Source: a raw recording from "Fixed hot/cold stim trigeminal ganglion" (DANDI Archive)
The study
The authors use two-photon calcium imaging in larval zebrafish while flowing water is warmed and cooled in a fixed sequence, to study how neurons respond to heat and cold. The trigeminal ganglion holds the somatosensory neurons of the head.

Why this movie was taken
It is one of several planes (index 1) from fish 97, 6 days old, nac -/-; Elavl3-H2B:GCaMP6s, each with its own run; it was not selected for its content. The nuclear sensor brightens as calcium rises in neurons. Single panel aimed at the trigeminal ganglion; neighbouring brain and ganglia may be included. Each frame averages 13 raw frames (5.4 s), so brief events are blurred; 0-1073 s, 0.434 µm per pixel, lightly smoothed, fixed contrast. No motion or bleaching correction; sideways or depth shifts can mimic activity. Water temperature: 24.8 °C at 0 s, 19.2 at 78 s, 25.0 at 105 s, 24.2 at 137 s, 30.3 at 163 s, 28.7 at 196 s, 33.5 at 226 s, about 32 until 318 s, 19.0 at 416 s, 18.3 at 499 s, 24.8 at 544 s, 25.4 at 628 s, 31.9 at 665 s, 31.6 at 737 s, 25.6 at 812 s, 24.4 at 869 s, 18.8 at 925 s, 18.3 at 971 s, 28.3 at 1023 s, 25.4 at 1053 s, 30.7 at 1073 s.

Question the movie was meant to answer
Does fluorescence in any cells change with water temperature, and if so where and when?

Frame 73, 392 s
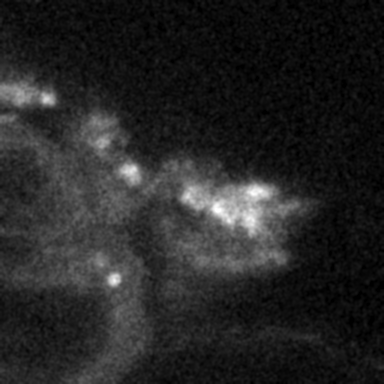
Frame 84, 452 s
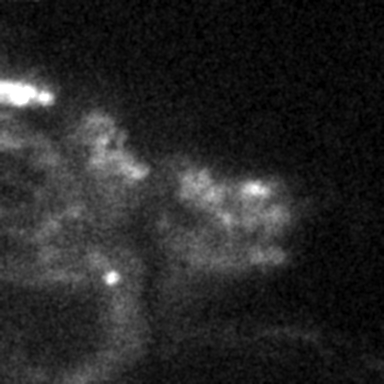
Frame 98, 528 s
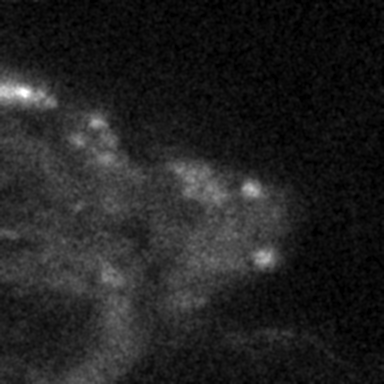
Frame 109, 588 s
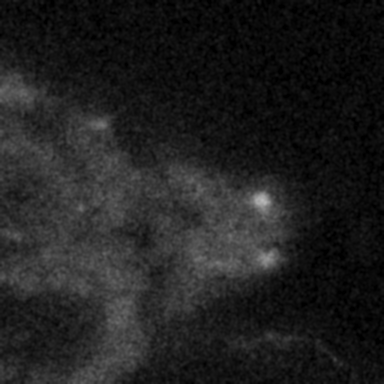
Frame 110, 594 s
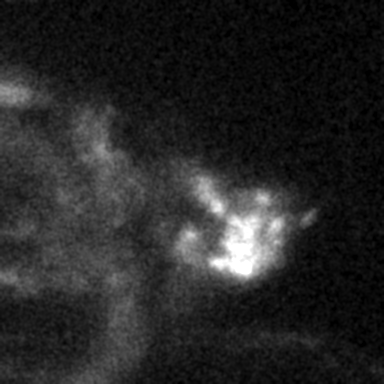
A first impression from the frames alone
Cooling cells may divide the temperature range by starting temperature. The mid-lobe nucleus is intense when water cools from about 32 °C (332-365 s) and again during the 31.6 to 25.6 °C fall (795-822 s), while the upper outer nucleus is not distinct in those frames. The opposite holds for cooling that starts near 25 °C: the upper outer nucleus is strong at 60-87 s and 888-931 s, while the mid-lobe place is weak or unresolved. When the 32 to 19 °C fall reaches cold water (392-425 s), both places are bright. This looks like range fractionation, in which different neurons report cooling over different intervals, rather than one cooling population. The caveat is that the mid-lobe cell also joins warm bursts and is bright at 316 s, before the listed fall, so it may carry residual excitation.

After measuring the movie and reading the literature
Two fish cooling neurons follow different temperature rules
In one larval zebrafish, one head sensory neuron lit up when water cooled below about 22-23 °C whatever the starting temperature, while its neighbour lit up mainly when cooling began from sustained warmth, but each is a single cell and bursts of activity cloud the second.

What cannot be settled comes first: one fixed temperature sequence cannot separate starting temperature from history, drop size and run order, and each of the two neurons described is one nucleus.

The first reader saw two neurons take turns: a mid-lobe nucleus bright when water cooled from about 32 °C, an upper outer nucleus when cooling began near 25 °C. After drift correction this is real. The mid-lobe cell averaged 79 and 66 units in the warm-start falls and 4 and 16 in the cool-start falls; the upper outer cell 4 and 6 against 67 and 78.

The upper outer cell does not care where cooling starts. It reached half its rise at 22.4, 23.0 and 22.3 °C from near 24, 32 and 24 °C. That is a cold threshold; the 31.6 to 25.6 °C fall never reaches it. Two things count against a tidy story. The same place also glows in warm and steady water, and it is unusual: only 1 of 18 cells was this constant, and 12 of 18 varied by more than 3 °C.

The mid-lobe cell is not simply a reporter of 31-24 °C. Late in the run, water falls from 28.3 to 25.4 °C at the same rate as before, and the cell gives 8 instead of 66. Matching drop size leaves 8.5 against 62 and 79. Preceding warmth is the best candidate, but bursts are a serious confound: the cell switched on in a single frame at 316 s with a ganglion-wide event, and again with bursts at 724 and 768 s. A burst alone does not readily explain 90 s of activity, or the burst-free climb at 779-801 s. No other movie held such a cell (0 of 5).

History dependence was broader. Of 24 cells that answered the earlier cooling, 22 gave less than half as much in the late fall. Selecting cells by a different fall gave 24 of 26, and drop matching 15 of 18. Fish 60 had changed focus; without it the count is 18 of 20 in two fish, one of them contributing three planes. One fish 60 cell went the other way. Simple fatigue is unlikely, since 19 of 24 still answered colder water late in the run. A general adaptation model did not cross-validate.

Thresholds, adapting cooling receptors and band-tuned cells are known in mammals. I found no zebrafish trigeminal report and no source paper. This is a new case of a known kind; the cause is untested. Equal steps from randomised starts, after matched warm or cold periods, would decide.

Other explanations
1. Range fractionation by absolute temperature. For: the two traces over the large falls. Against: mid-lobe near silence at 28.3-25.4 °C late in the run, no second such cell in 5 movies, and most cells shifting their half-rise with start. About 15%.

2. Residual burst excitation of the mid-lobe cell, no cooling response. For: single-frame onset at 316 s, bursts at 724 and 768 s. Against: about 90 s of activity although the 256 and 594 s bursts faded in a few frames; burst-free climb at 779-801 s. About 25% as sole cause.

3. Depth or sideways shift. For: up to about 6 px of movement; background texture between the late fall and the 775-812 s fall correlates 0.67 against split-half 0.75-0.81 here, and 0.41 against 0.88 in fish 60, so that fish's contrast may be focus. Against: positions repeat within a few pixels; the late window matches the first mid-lobe episode at 0.80. About 10% for this movie.

4. Habituation. For: plane 3 cell (275,231) answered the first 24 to 19 °C fall (57) but not the second (4). Against: 19 of 24 cells with the earlier response still answered at 895-930 s, later in the run. About 10%.

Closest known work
Nearest: PMC7025288 (opened at passages), review. Mild-cooling receptors respond to small drops and adapt; high-threshold cells answer stronger cold; graded population coding in trigeminal imaging, and one dorsal root ganglion study with cells tuned to a temperature band. Same: thresholds, adaptation and the reader's band-tuning idea. Differs: mammals.

PMC11655194 (opened at passages): cultured mouse trigeminal cold cells, low-threshold (above 26.5 °C; mean 28.8) and high-threshold (mean 24.1). Same: two threshold groups. Differs: culture, mouse; the passages read do not vary starting temperature or history.

PMC10624821, PMC9701816 (abstracts only): fly thermosensory responses to change or rate. Differs: insects.

Left as new: seeing this in living zebrafish trigeminal cells, with a history comparison; no new principle.

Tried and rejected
- Phase correlation was dominated by bright cells; replaced by clipped-image shift search.
- Mid-lobe cell sought in plane 0: only weak signals (15-26), identity uncertain.
- Selection bias: choosing cells by the 318-400 s fall instead, 24 of 26 gave less than half in the late fall, while only 6 of 26 did so in the 760-820 s fall. Choosing by the late fall finds 2 cells, one of which (fish 60) goes the other way, 44 against 13.
- Drop-matched (1.5-2.9 °C): 15 of 18 and 19 of 22 cells, so weaker support; windows are only 1-3 frames.
- Against a general model: over 64 cells adaptation raised median R2 from 0.18 to 0.55, but cross-validated medians were -0.09 and 0.02, better in 36 of 64.
- Plane 4 is uninformative: texture split-half only 0.29-0.55.
- Averaging and clipping: 5.4 s frames hide order within a burst, and display clipping flattens peaks; neither can make a cell absent in one fall and bright in another. Depth shift could, and is only partly excluded. Planes of one fish may share cells, so counts are not fully independent.
- A red patch outside the ganglion in planes 3 and 4 was not pursued.

